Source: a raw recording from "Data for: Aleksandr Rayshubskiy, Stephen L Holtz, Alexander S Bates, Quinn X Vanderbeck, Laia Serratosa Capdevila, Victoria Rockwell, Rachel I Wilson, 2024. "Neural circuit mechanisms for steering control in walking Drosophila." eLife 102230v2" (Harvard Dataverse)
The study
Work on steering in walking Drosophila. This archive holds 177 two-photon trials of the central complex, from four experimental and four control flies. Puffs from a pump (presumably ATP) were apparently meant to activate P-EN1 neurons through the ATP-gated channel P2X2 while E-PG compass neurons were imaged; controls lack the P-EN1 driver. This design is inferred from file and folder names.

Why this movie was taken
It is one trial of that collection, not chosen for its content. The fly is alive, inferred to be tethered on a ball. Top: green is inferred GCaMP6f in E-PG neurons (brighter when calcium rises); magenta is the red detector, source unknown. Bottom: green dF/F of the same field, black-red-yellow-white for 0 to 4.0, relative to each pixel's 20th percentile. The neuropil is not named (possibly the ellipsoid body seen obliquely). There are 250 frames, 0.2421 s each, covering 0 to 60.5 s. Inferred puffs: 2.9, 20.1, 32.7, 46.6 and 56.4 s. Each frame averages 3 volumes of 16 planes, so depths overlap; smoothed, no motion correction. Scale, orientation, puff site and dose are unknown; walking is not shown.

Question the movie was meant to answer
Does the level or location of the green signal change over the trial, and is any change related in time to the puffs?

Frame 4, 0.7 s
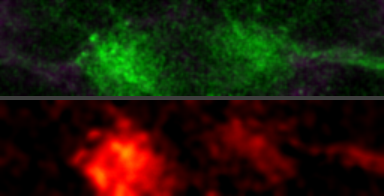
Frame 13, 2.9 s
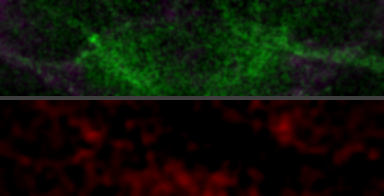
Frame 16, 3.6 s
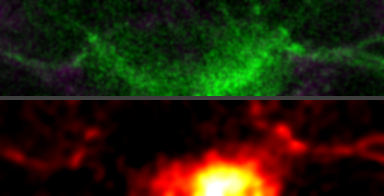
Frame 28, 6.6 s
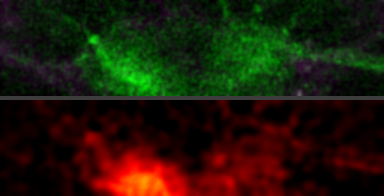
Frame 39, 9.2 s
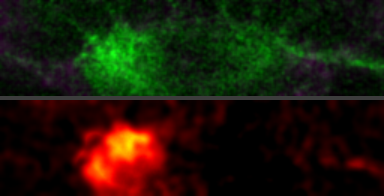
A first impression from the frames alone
The bump repeatedly returns to the same flank after being displaced. Seen: a clear bump occupies the opposite flank at 0.7-1.7, 6.6-9.2, 13.8-15.6, 18.5-19.2, 29.2-31.8, 39.6-42, 45.4-46.7, 53.5-55.9 and 59.0-60.5 s. After every puff it eventually comes back there, with delays from about 2.6 to 9 s. The responding flank holds a bump without a recent puff only briefly (for example 17.3 s). Inference: the fly may be steering back to a preferred heading after its compass was displaced, or visual input may pull the bump home, or the ring may have a favoured position. The first would make each puff a perturbation followed by behavioural correction, which fits a study of steering.

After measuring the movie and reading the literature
Fly compass returns to one heading after jolts
After a chemical puff knocked a fly's internal compass signal aside, it usually settled again near its earlier position within about 3 to 10 seconds; the published study was built around this effect, but this movie does not show whether the fly turned, and the experimenters chose when to puff.

What is untested comes first. The explanation needs ball rotation aligned to each return, and these movies carry none. The cause of the return cannot be decided from them.

E-PG neurons carry one bump of activity whose place around the ellipsoid body stands for heading. In this trial of one fly the bump sat at 193-204 deg (image left) in the two seconds before each of five puffs, and all five moved it to 303-317 deg. It re-entered the old zone after 5 of 5 puffs, 2.7 to 9 s later. Under a stricter rule (1 s pre-puff window, dwelling rather than passing) it did so after 4 of 5; the fifth, at 32.7 s, depends on how its weak pre-puff bump is measured. Away from puffs 73% of bump frames lay within 45 deg of 200 deg. Raw green agrees, and image shift is small. The reader's observation stands.

Its weight is limited. The bump wanders enough that passing through an arbitrary position is just as common: 4 of 5 against 4.1 expected. Only tight settling exceeds chance in this movie (4 of 5 against 1.6, p=0.03, the best of four variants). Over four puffed movies of two flies it is clearer: 13 of 17 puffs against 5.9 expected. Puffs were hand-timed to give large jumps, so some agreement of pre-puff positions reflects the experimenter waiting; trial 14 shows two puffs given away from the bump's usual place.

The favoured place is top in trial 14 and right in fly 23, which weakens a fixed anatomical attractor, but trial differences are not significant (p=0.056 and 0.23). The one control examined had no common jump.

The source paper reports the effect from this experiment with walking recorded: P-EN1 stimulation makes the bump jump, and a compensatory turn returns it to its initial location in 40% of trials, typically the short way and with variable delay. Captions 4A-E indicate it is plotted. The earlier paper it cites could not be opened.

Two of five returns here (2.9, 56.4 s) are prompt and short. Three (20.1, 32.7, 46.6 s) travel on through right and top, with one-second gaps, and take 6.5-9 s. These run against the typical short-way correction and may be ordinary turning.

Steering back to a goal is the likeliest account (about 60%), and that rests on the paper's behaviour data more than on this movie. It is the intended, published effect; the only unreported detail is the long-way path in 3 of 5 puffs, which these data cannot interpret.

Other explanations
1. Experimenter timing (about 85% likely to contribute to the equal pre-puff phases). For: manual timing stated in Methods; in trial 14 two puffs (10.8, 58.3 s) came at 204-206 deg although the bump's usual place was the top. Against as sole cause: left dwell before the first puff, and 73% of undisturbed bump frames there. Not separable here, because an experimenter who waits for a return makes returns certain before the next puff.
2. Spontaneous wandering through the ring (about 30% as main cause; better than even for the 3 long-way returns). For: arbitrary positions are passed almost as often (4.1 of 5 expected); the paper reports 35% return after coincidental jumps in controls. Against: tight settling 13 of 17 against 5.9 expected over four movies.
3. Fixed favoured anatomical place or uneven indicator (about 5%). Against: home differs across trials of fly17 and in fly23. But the formal tests are not significant (trial 4 v 14 p=0.056; three trials p=0.23), so it is weakened, not excluded.
4. Visual cue pulling the bump home without turning (about 5%). The Figure 4 Methods I read mention no cue; untested.
5. Movement, baseline, averaging or display artefact (under 2% for the returns). Each frame averages 3 volumes and 16 planes; this can blend two positions in one frame (frame 244) and hide fast motion, and the clipped lower ring biases phase, but neither can make second-long dwells on one flank that are also in raw green.

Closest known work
Nearest opened: PMC12279373, the source paper: same perturbation, readout and result, with ball and DNa02 records. What is left as new: only the 3 of 5 long-way paths in this trial, cause unknown.
Green et al. 2019, PMC7688015: opening attempted, not in the open collection; known only through the source paper's statement that it used this stimulation and reported the compensatory turn, with less variable delay.
PMC10881393 (passages opened): after virtual rotation by bar jumps flies turn back to their previous heading, E-PG imaged; there the cue is moved, not the bump.
PMC10881397 (passages opened): compensatory turns to the goal after cue jumps; P2X2 used in PFL2, not P-EN1.
PMC12714015 (search opening only, not opened): flies keep a goal angle for days to weeks.

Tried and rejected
- Simple return as evidence of a goal: 4 of 5 against 4.1 expected, p=0.82. Not evidence by itself.
- Long-way trials as ones the paper would discard for fading: by a within-movie version of its rule (below the 7th percentile for >1 s) none of the 17 puffs is flagged. My earlier suggestion is withdrawn; the paper's own percentile is per experiment and cannot be computed here.
- Fixed anatomical home: other homes in trial 14 and fly23.
- Each trial has its own goal: p=0.23; trial 4 v 14 p=0.056. Not shown.
- No-puff movie as a dwell test: 8 bump frames, uninformative.
- Motion, saturation, repeated frames: not the cause.
- Splice at 58.8-59.0 s: tissue is continuous; a fast rotation and a hop cannot be told apart.

